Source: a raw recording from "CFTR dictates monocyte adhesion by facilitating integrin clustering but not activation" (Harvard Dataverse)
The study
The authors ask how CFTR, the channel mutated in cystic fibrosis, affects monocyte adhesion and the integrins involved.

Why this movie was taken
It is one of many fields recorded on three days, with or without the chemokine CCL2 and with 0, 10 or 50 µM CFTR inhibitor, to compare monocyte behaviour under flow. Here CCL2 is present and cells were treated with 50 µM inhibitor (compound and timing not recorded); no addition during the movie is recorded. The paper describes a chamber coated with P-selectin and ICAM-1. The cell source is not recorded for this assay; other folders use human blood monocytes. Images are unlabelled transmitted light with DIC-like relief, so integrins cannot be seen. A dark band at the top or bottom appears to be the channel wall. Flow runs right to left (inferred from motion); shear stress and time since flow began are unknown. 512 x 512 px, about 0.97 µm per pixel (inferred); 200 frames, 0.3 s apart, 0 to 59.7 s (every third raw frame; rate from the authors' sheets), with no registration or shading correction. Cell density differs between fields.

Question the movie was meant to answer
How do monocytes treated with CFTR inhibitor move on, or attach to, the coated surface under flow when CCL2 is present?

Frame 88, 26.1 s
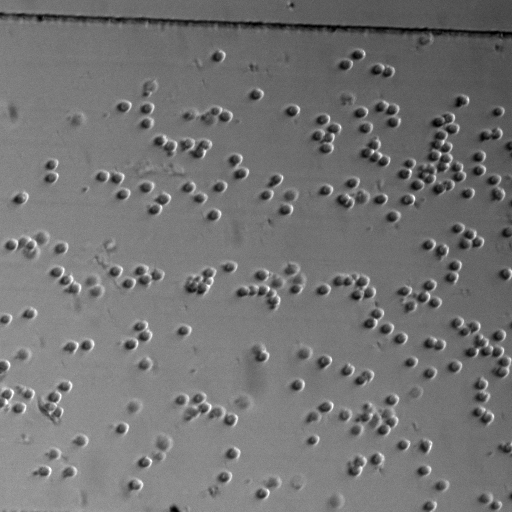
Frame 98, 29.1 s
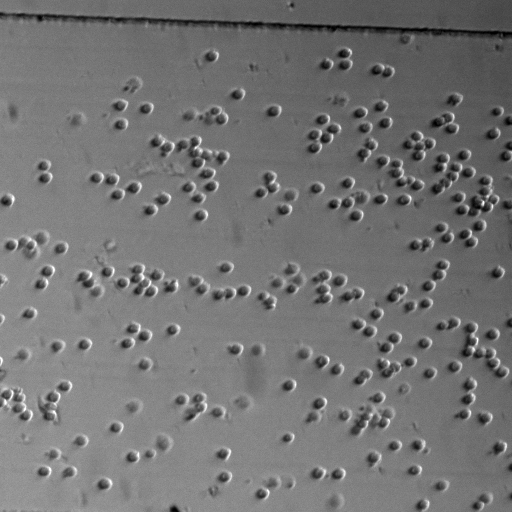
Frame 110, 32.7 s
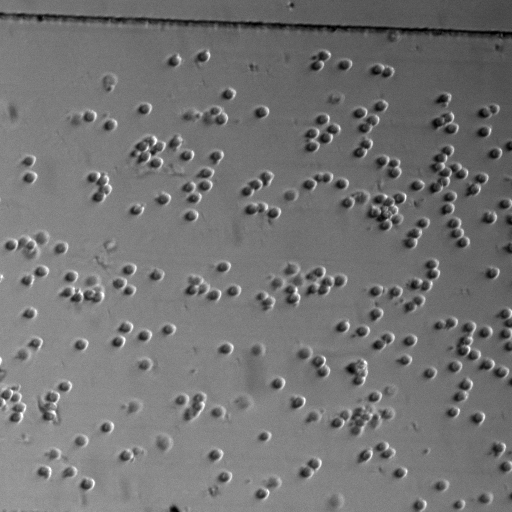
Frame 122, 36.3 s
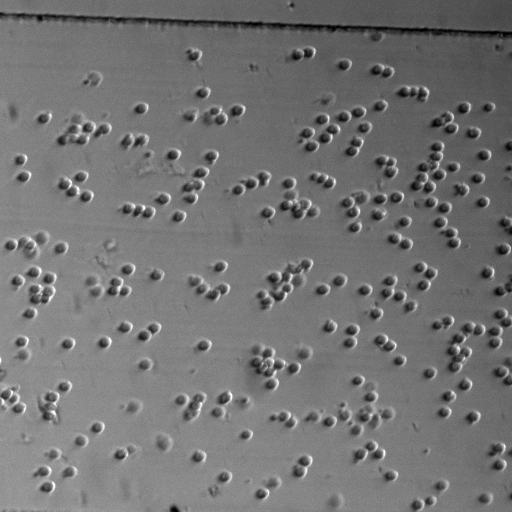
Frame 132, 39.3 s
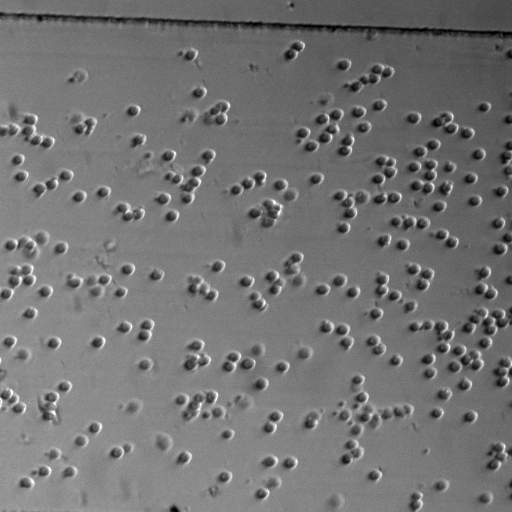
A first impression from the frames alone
Single-cell hops cluster around 20-35 µm, near one cell circumference. The noted hops of single cells (for example 24.6-25.2, 26.7-27.0, 36.9-37.2, 52.8-53.4, after 55.2 and after 58.8 s) all measure roughly 20-35 µm, and several end with no visible neighbour. Rebinding at random could give a broader range. A speculative explanation is that adhesion receptors are concentrated on one side, so a released cell travels about one turn before a sticky region faces the surface again. Stretching and catching of membrane tethers, known in rolling leukocytes, could also set a length. Selection is a serious concern, because longer hops are lost by linking and shorter ones look like rolling.

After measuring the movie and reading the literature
No preferred hop length; rolling speed varies per turn
White blood cells rolling in flow do not hop by a favourite distance, but on average their slow and fast spells weakly repeat about every 32 µm, close to one turn of the cell, a pattern already reported in another blood cell line.

A monocyte rolling over a selectin surface sometimes lets go and lands a little downstream. The first reader thought such hops bunched at 20-35 µm, near one turn of the cell. Hops are real: tracking finds events of 21-37 px near 4 of the 6 named moments, several confirmed by eye. The bunching is not, in 6 of 6 fields. Counted without tracking or as tracked hops, lengths fall steadily from about 4 µm. In the named interval only 8 of 28 isolated hops above 10 µm lie in 20-35 µm; over the whole movie 14 are seen and 13.7 expected from a smooth curve. Pooling 768 hops shows no peak. The method recovered 91 of 91 planted hops and showed a planted cluster, though these were easy cases. A fitted bump near 20-22 µm in the crowded data of two fields was beaten by a power law and vanished for isolated cells.

The proposed mechanism fares a little better. If one side of a cell is stickier, the place where it slows should repeat once per turn. On average it does, weakly: across 417 track segments, slowness correlates with itself at 30-34 µm in 6 of 6 fields and not in block-shuffled tracks. The distance is the same in slow and fast cells, which argues against pump rhythm. Different cells crossing the same place do not slow together. Cell texture recurs at a similar distance, as rotation would give. Fast episodes start 28-40 µm apart 128 times against about 83 in shuffled tracks.

There is evidence the other way. One stretch of 32 µm predicts the next by only 0.055±0.016. With a second position measure the peak is much weaker. Apparent wobble would need 1.6-2 px to mimic it, more than the 0.3 px disagreement between measures, but wobble shared by both, or a non-round cell, is not excluded. I did not count how many cells are periodic or follow rotation cell by cell. Uneven adhesion is therefore untested here, about 60% likely. Thinning to 0.3 s hides detail within a hop but cannot create a 32-µm period; averaging may hide that only some cells show it.

The kind is known. HL-60 cells on P-selectin show once-per-turn, patchy adhesion by rotation tracking and molecular footprints, though not by translation alone (PMC5349612). Left as new are the cell type, the surface and the treatments, from one day with one field per control. Tether breaks also give forward jumps (PMC4928115) but are invisible here. The source paper could not be opened; its record does not mention this.

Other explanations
Selection for the 20-35 µm cluster: favoured, see (1).
Apparent wobble of the centroid as an off-centre nucleus rotates: simulation needs 1.6-2 px amplitude; template and silhouette positions differ by about 0.3 px SD, and this size of wobble cannot make 6-px steps. Against me: with silhouette positions the peak is much weaker (main, 30 tracks: 0.00 at 34 µm between -0.21 and -0.11; field 3, 43 tracks: -0.03 at 30 µm between -0.18 and -0.14), and wobble shared by both measures is not excluded. About 20% as main cause.
Non-round or flattened cell (mechanical once-per-turn change): not separable here, about 20%.
Sticky spots on the substrate: different cells at the same place do not slow together (r -0.04 to 0.06, six fields). <3%.
Pump pulsation: largest share of any temporal period 0.03-0.10; lag independent of speed. <3%.
Landing on neighbours sets hop length: 13/26 hops of 15-36 µm in main arrive within 18 px of a cell v 0.52 for random landing. In field 1, 9/13 v 0.58 and NA 6/10 v 0.56: also no clear excess.
Tether breakage: published forward microjumps (PMC4928115) could trigger single hops; tethers are invisible here.

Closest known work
PMC5349612 (opened, passages), nearest: HL-60 cells rolling on P-selectin show dwell-time autocorrelation peaks at every full turn (30 cells); molecular footprints are periodic in 51 of 63 tracks; transient detachments are described. Same: slow/fast pattern repeating at one circumference. Different: there rotation was tracked and footprints measured, so uneven adhesion was shown; here it is inferred. Their translation-only control showed no periodicity; here translation alone shows a weak average one. Left as new: monocytes, a surface described as P-selectin+ICAM-1, fields with and without CCL2 and inhibitor.
PMC4928115 (opened, passages): mouse neutrophils on P-selectin; tethers 2-30 µm, tether break gives a forward microjump. Same: abrupt forward jumps. Different: tethers visualised, high shear; no preferred jump length in the passages read.
PMC8230032 (opening only): review, tethers about 20 µm.
PMC3656870 (opening only): THP-1 tethers in arrest on VCAM-1; not about hop spacing.

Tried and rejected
Tests still missing: rotation followed per cell with dwell folded on angle; a count of periodic cells; a formal test of the silhouette result; raw 10 frames/s; labelled PSGL-1 or tethers; other shear rates or days. None can be done with the material or calls left.
Went against the once-per-turn reading: weaker silhouette peak; turn-to-turn correlation only 0.055±0.016; weakest contrast in NA+inhibitor (lower limit 0.01); isolated cells in the NA field peak at 40, not 32 µm (n=23); second-turn peaks near 60-68 µm are small. The step shuffle for fast-episode spacing destroys short-range correlation, so it is a weaker null than the block shuffle.
Went against 'no mode': a bump beat the two-exponential fit by about 6 AIC for all hops in main and field 1, at 20-22 µm near or at the edge of its range; a power law beat it in both, and it vanished for isolated cells.
Processing: only every third raw frame is kept, so hops finished within 0.3 s have no internal detail; typical steps of about 1 µm per frame cannot create a 32-µm period. Tracks were split at steps >20 px, so the periodicity analysis leaves out long hops; one cell may give several segments; averaging may hide that only some cells are periodic. 77 isolated tracks in main ended unlinked, undercounting long hops. A check used a wrong end-frame column, redone in a check. Folders other5 and other8 were present but not opened by me and not analysed.

